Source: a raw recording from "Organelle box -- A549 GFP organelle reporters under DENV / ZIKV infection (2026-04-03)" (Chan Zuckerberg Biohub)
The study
Live A549 human lung adenocarcinoma cells, each well carrying one GFP-tagged organelle marker, were imaged in 3D every 6 h on a spinning-disk confocal, either uninfected (two wells) or with dengue or Zika virus added.

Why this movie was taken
It is one of nine dengue fields filmed with this marker in well C5, part of a systematic collection comparing organelles across conditions; it was not chosen for what it shows. Left: GFP-tagged GOLGA2, a Golgi apparatus marker, as a maximum projection that may not span the whole cell depth (gamma 0.7, fixed contrast, brightest parts can saturate). Right: label-free phase of the same field, one plane, reconstructed from brightfield. There are 4 frames, at 0, 6, 12 and 18 h after the first; filming began a few hours after virus was added, at an unstated dose. Scale 0.352 µm per pixel. No channel reports which cells are infected. Cells can move, divide or detach unseen between frames, and bleaching, drift and focus are uncorrected. Fields of one well may overlap and are not independent replicates.

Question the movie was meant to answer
In a well given dengue virus, do the Golgi marker's distribution and brightness, and the cells' shape and number, change over 18 h, and if so how, compared with uninfected and Zika wells?

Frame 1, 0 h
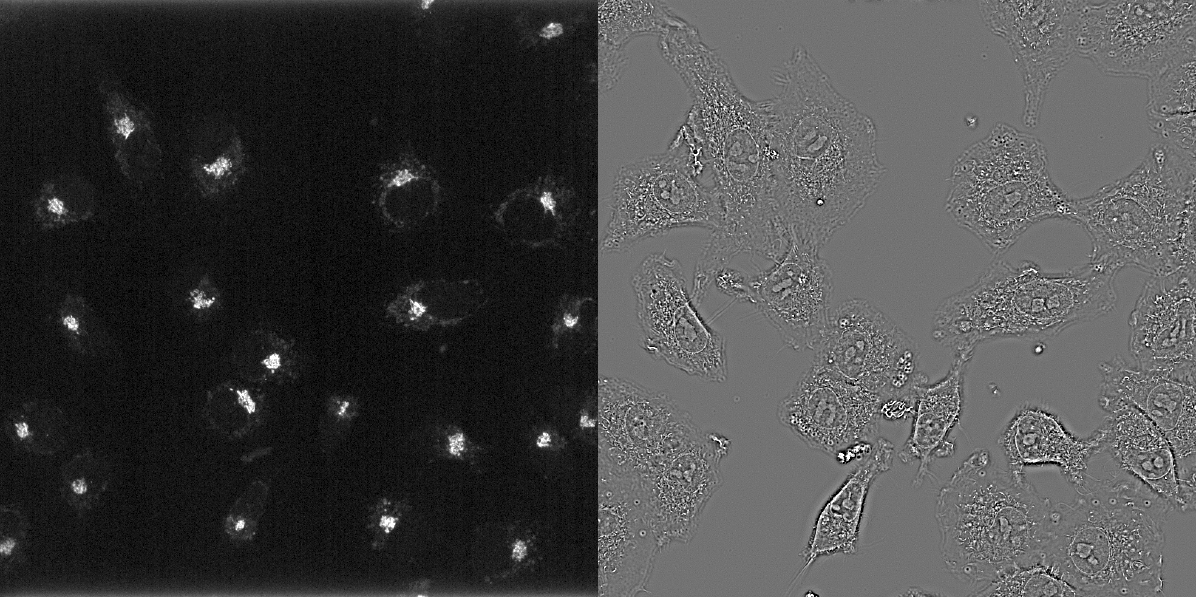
These A549 lung epithelial cells each carry a single Golgi ribbon beside the nucleus, marked by GFP-tagged GOLGA2 (GM130). From other work, GOLGA2 is a matrix protein of the cis-Golgi, where it helps tether vesicles arriving from the ER and link stacks into a ribbon. Dynein gathers those stacks along microtubules near the centrosome. Dengue copies its RNA on remodelled ER membranes and buds into the ER; its particles then pass through the Golgi, where furin cleaves prM as they mature. The experiment asks whether that traffic, or the stress of infection, disperses or dims the Golgi and harms the cells.

At this first time point the secretory system looks intact: nearly every marked cell has one compact cluster on one side of its nucleus, resolved in the close-up into tightly packed grains and short ribbons. Fainter puncta and haze ring several nuclei, probably peripheral Golgi elements, ER-Golgi intermediates or unbound GOLGA2, though autofluorescence could contribute. Most cells are flat, spread and attached, with clear nuclei and nucleoli; a few are narrower with sharper edges, which could reflect retraction, migration or ordinary variation. A few hours after virus addition, any infection may still be early, and nothing here identifies infected cells.

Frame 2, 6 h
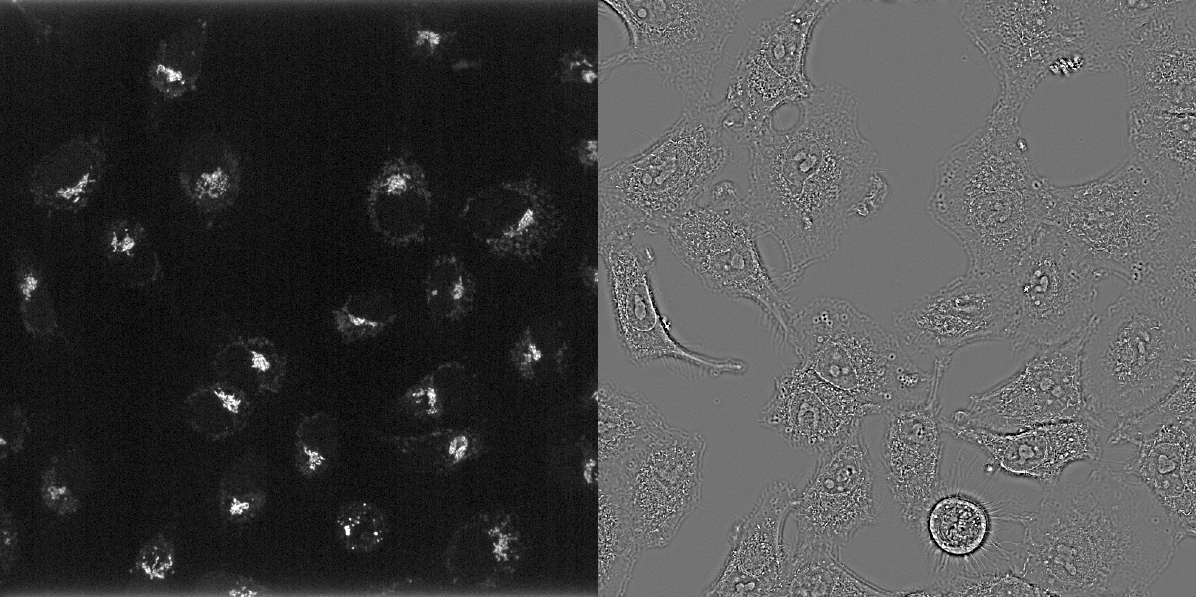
One cell has rounded up and broken its Golgi ribbon into bright spots and a few larger remnants scattered around the cell, most likely because it is entering or passing through mitosis. In other mammalian cells, CDK1 phosphorylates GOLGA2 at mitotic entry, which blocks its binding to the tether p115 and helps the ribbon come apart so both daughters can inherit it (PMC8834581). The smooth round outline, with fine retraction fibres still anchored to the substrate, fits mitosis better than death, although no chromosomes are resolved and virus-induced rounding cannot be excluded.

The neighbours keep a Golgi beside the nucleus, but the typical ribbon has loosened: one opens into a ring, others into short strands. The median spread of a cluster about its centre grows from about 2.0 to 2.6 µm, and about a third of clusters now exceed 3 µm, where none did before. Migration, cell-cycle stage, early infection or a focus change could each contribute. The cells have rearranged and remain mostly spread, one trailing a long tail, with no obvious loss in number. So Golgi ribbons relax across much of the field without leaving the nucleus, and without evident cell damage.

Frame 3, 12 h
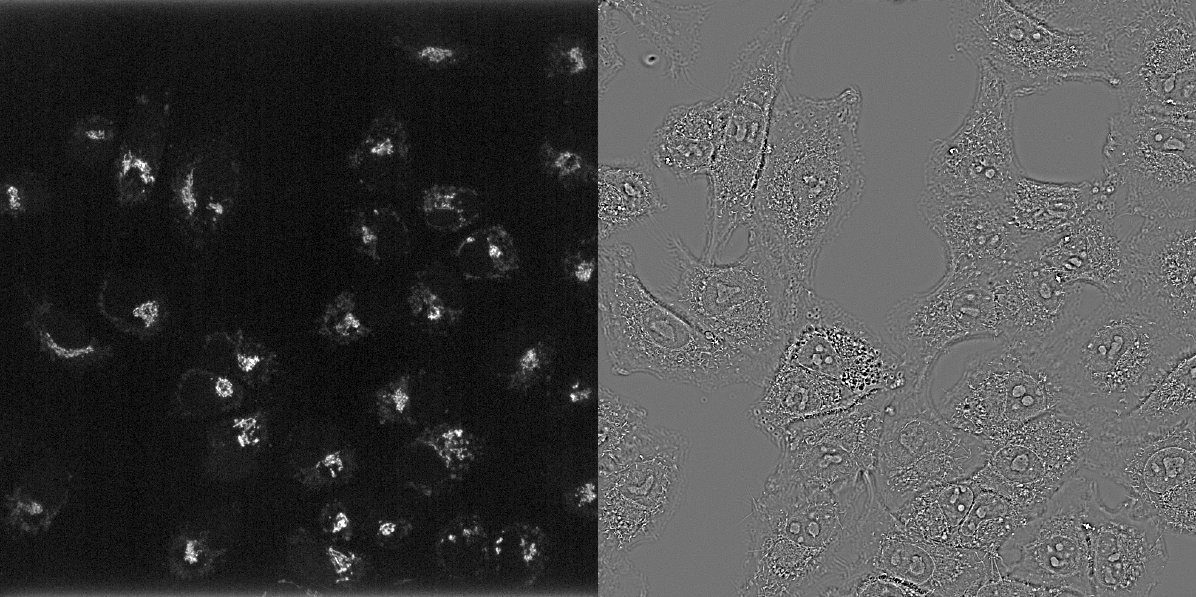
The cell that had scattered its Golgi has probably finished mitosis and rebuilt it. The rounded cell is gone, and about where it stood two small, flattened cells lie side by side, each with one compact GOLGA2 cluster. This supports the mitosis reading over virus-induced death, though division itself fell between frames. In other mammalian cells, mitotic phosphorylation is reversed at mitotic exit, letting inherited fragments fuse and gather near the centrosome. A nearby adjacent pair, standing where one broad cell lay at 6 h, has Golgi split into several pieces, perhaps also recent daughters still reassembling.

Elsewhere the Golgi stays beside the nucleus but varies in shape: one ribbon stretches along its nucleus, another forms a small ring, and others remain looser than at the start. Migration and cell spreading could explain this, as could infection. The clusters are also dimmer, their typical peak about a quarter below 0 h; bleaching, focus or marker spreading over a looser ribbon could do this without loss of protein. One cell has filled with strongly refractile granules, possibly lipid droplets or vacuoles, yet the Golgi there remains compact. The cells are packed more closely, with more marked Golgi than before and no evident loss, so no general Golgi collapse or cell death is visible here.

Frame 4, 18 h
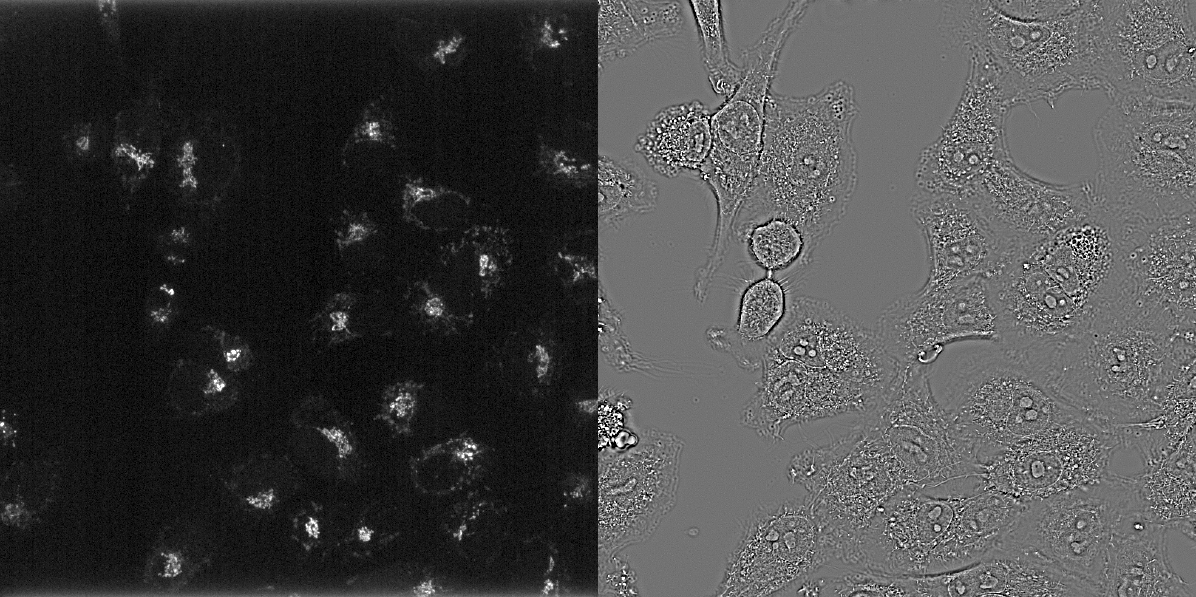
One cell has divided and is now in late cytokinesis: two rounded daughters remain joined by a thin bridge, and each holds two GOLGA2 clusters on opposite sides. In other mammalian cells, inherited Golgi fragments regrow at telophase as such twins, one by the centrosome and a smaller one toward the midbody, which then crosses over and fuses with it (PMC4679863). The earlier daughter pair keeps its compact Golgi, so division and Golgi rebuilding continue in this dengue-exposed well.

Most neighbours retain a Golgi beside the nucleus, still looser than at the start. One, probably from the pair with split Golgi at 12 h, still has scattered pieces, which weakens my suggestion of reassembly after mitosis; infection or stress is possible. The cell packed with granules at 12 h has lost most of its refractile look, but another cell now carries a dense patch of similar granules, with faint GOLGA2 puncta spread around a compact core. A small cell that was flat has contracted and blebbed while keeping a compact, dim Golgi; uninfected cells in this experiment can look like this too. At the field's edge a contracted, strongly vesiculated cell with scattered GOLGA2 spots may be dying. With no infection reporter, none of these individual changes can be assigned to dengue; there is no general Golgi collapse or cell loss by 18 h.

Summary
In these A549 cells, the cis-Golgi matrix protein GOLGA2 marks a ribbon that dynein normally gathers beside the nucleus. From other work, dengue assembles on ER membranes and matures through the Golgi, so infection could disturb this organelle.

At 0 h nearly every marked cell had one compact, bright Golgi. At 6 h one cell had rounded and scattered its Golgi, probably in mitosis. By 12 h two small cells with compact Golgi stood near its place, fitting division and reassembly, though the division itself was not seen. Other ribbons had opened into rings, strands or pieces from 6 h onward. One cell was full of refractile granules at 12 h and much less so at 18 h, when another cell had gained a granule patch. At 18 h one cell was in late cytokinesis, a small cell had contracted and blebbed, and a vesiculated cell at the field's edge may have been dying. The cells thus kept dividing, moving and rebuilding their Golgi in the presence of dengue.

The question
Partly. Most Golgi stay beside the nucleus but loosen: median cluster spread rises from about 2.0 µm at 0 h to 2.4–2.6 µm afterwards, and clusters wider than 3 µm go from none to about a third. Three uninfected fields, from two wells, stay near 2 µm, with under a tenth that wide at 18 h. A second dengue field loosens more, to about 3.1 µm; one Zika field is already loose at 0 h and reaches about 3.5 µm. Dengue and Zika are reported to disperse GM130 in other cell lines by 48 h (PMC8648732), so the loosening fits a response to infection. Well-to-well differences and the denser growth of the control fields remain alternatives.

GOLGA2 clusters also dim by about 30%, but uninfected fields lose up to as much, so dimming is not specific to dengue and may be bleaching. Marked Golgi rise from roughly 20 to 30 per field, by division, migration or both, and most cells remain spread; the control fields also gain cells and fill in further. Contracted, vesiculated cells are rare here but several in the other dengue field and the Zika field at 18 h. Infected cells are unmarked, and each virus has only one well, so cause is not proven.

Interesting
1. Each late-cytokinesis daughter at 18 h holds two GOLGA2 clusters, as described for normal division (PMC4679863); a dividing pair in an uninfected well shows the same. Post-mitotic Golgi regrowth therefore appears ordinary here despite virus exposure. I am confident of the clusters, less of their fate. Imaging every few minutes with centrosome and microtubule markers would test whether they merge on a normal schedule.

2. The granule-filled cell at 12 h keeps a compact Golgi on the same side of its nucleus from 0 to 18 h. Its granules could be lipid droplets or vacuoles, cleared or moved out of focus by 18 h. The Golgi position is fairly clear; the granules' identity is a guess. Lipid and lysosome dyes, phase stacks and later staining for dengue envelope protein would help.

3. The cell with a stretched, crescent Golgi at 12 h is no longer in its place at 18 h, where retraction fibres remain nearby. It may have migrated away, or be the contracted cell at the edge. My confidence in either is low; frequent imaging with a death dye and an infection reporter would distinguish them.

